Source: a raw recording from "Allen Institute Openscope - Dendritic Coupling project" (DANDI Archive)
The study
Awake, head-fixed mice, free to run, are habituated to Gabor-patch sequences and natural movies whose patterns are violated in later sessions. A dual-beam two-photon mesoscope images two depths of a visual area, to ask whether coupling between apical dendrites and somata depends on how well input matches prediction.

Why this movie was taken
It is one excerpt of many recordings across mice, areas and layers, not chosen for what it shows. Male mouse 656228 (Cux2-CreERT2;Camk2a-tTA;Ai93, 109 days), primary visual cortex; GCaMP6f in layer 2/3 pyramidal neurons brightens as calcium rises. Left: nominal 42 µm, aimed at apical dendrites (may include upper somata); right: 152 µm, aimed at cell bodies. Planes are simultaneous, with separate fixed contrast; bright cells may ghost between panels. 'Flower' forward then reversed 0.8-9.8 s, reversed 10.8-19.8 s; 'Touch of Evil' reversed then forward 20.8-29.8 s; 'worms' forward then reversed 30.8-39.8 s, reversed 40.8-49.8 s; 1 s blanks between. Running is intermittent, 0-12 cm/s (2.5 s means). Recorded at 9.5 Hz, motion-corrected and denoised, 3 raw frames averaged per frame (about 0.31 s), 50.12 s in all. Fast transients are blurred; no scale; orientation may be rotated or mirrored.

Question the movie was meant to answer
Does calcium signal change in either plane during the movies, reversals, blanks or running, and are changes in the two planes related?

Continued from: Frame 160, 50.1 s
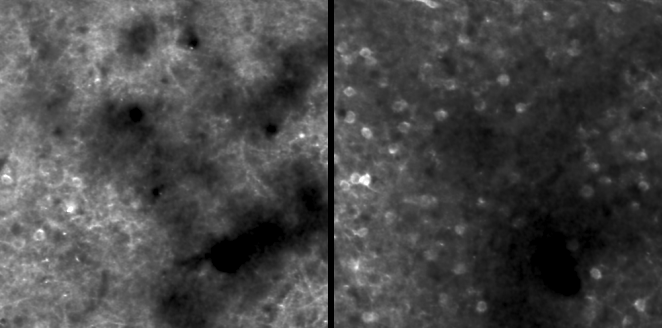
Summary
Layer 2/3 pyramidal neurons in V1 combine feedforward and local input, arriving mainly on basal and perisomatic dendrites, with long-range input to apical tufts. Firing or dendritic events admit calcium, which GCaMP6f reports until pumps clear it. Here somatic activity stayed sparse and staggered, as expected if inhibition holds most cells near threshold. One deep neuron fired strongly twice, at about 6.6–7.9 s and 16.4–18.6 s; another held high calcium at 28.1–30.6 s, with two dendritic peaks suggesting repeated bursts. A deep edge neuron fired at 3.5–4.1, 17.7–18.6 and 33.4–33.7 s. In the shallow plane, two upper layer 2 somata flared together at 24.0–24.9 s, and another near a vessel at 34.7–35.6 s. Beneath these events, neuropil in both planes rose and fell together, from about 15% below to 10–14% above its usual level, peaking near 24.3, 32.5, 35 and 40–41 s and dipping near 31.5, 37.5 and 44.4 s. A deep cluster stayed bright throughout, probably from high expression.

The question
Partly. Calcium changes in single cells of both planes, and in the neuropil as a whole, but not consistently at movie onsets, probable reversals or blanks: the neuropil rose slightly after one onset and fell or stayed flat after others. The twice-active deep neuron began 5.6–5.8 s into each flower clip, so it probably answers the same content; two passes cannot establish a mismatch signal.

The planes are related at the population level: their neuropil signals correlate at about 0.95. Similar correlations (0.87–0.93) appear in three other animals, one of them stationary, so this is a general feature and not proof that tufts drive somata. For one cell, the best evidence is 28.1–28.7 s, when shallow segments along the heading of the active neuron's trunk peak with its dendrites. Soma-shaped shallow patches over two active deep cells are probably ghosts. Running, known here only as 2.5 s means, relates weakly to neuropil level (correlation 0.3–0.5, 20 values), which does not establish an effect.

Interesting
Neuropil at the two depths fluctuates in step, sometimes by a quarter within a second. Shared brain-state-dependent input is likely, since V1 neuropil is known to be highly coherent (PMC5519560) and quiet somata changed proportionally less than neuropil. My confidence is moderate: blood occlusion also alters two-photon signals, although the average GFP change at locomotion onset was only about 1% (PMC12119086), and the vessel margins vary with the signal. A calcium-independent fluorophore with pupil and running traces would separate these.

Two distant upper layer 2 neurons rise by 24.0 s and fall almost in step, during a neuropil peak in both planes. That favours a common drive, but it is one event. Repeating the clip and comparing trial-by-trial correlations would test it.

In the deep cell, shallow segments joined the first dendritic peak at 28.4 s but not the second at 29.3 s, when a different shallow process lit. Successive bursts may recruit different tuft branches. My confidence is low, because the branches were not traced between planes. A structural stack of the same cell and faster, unsaturated imaging would test it.

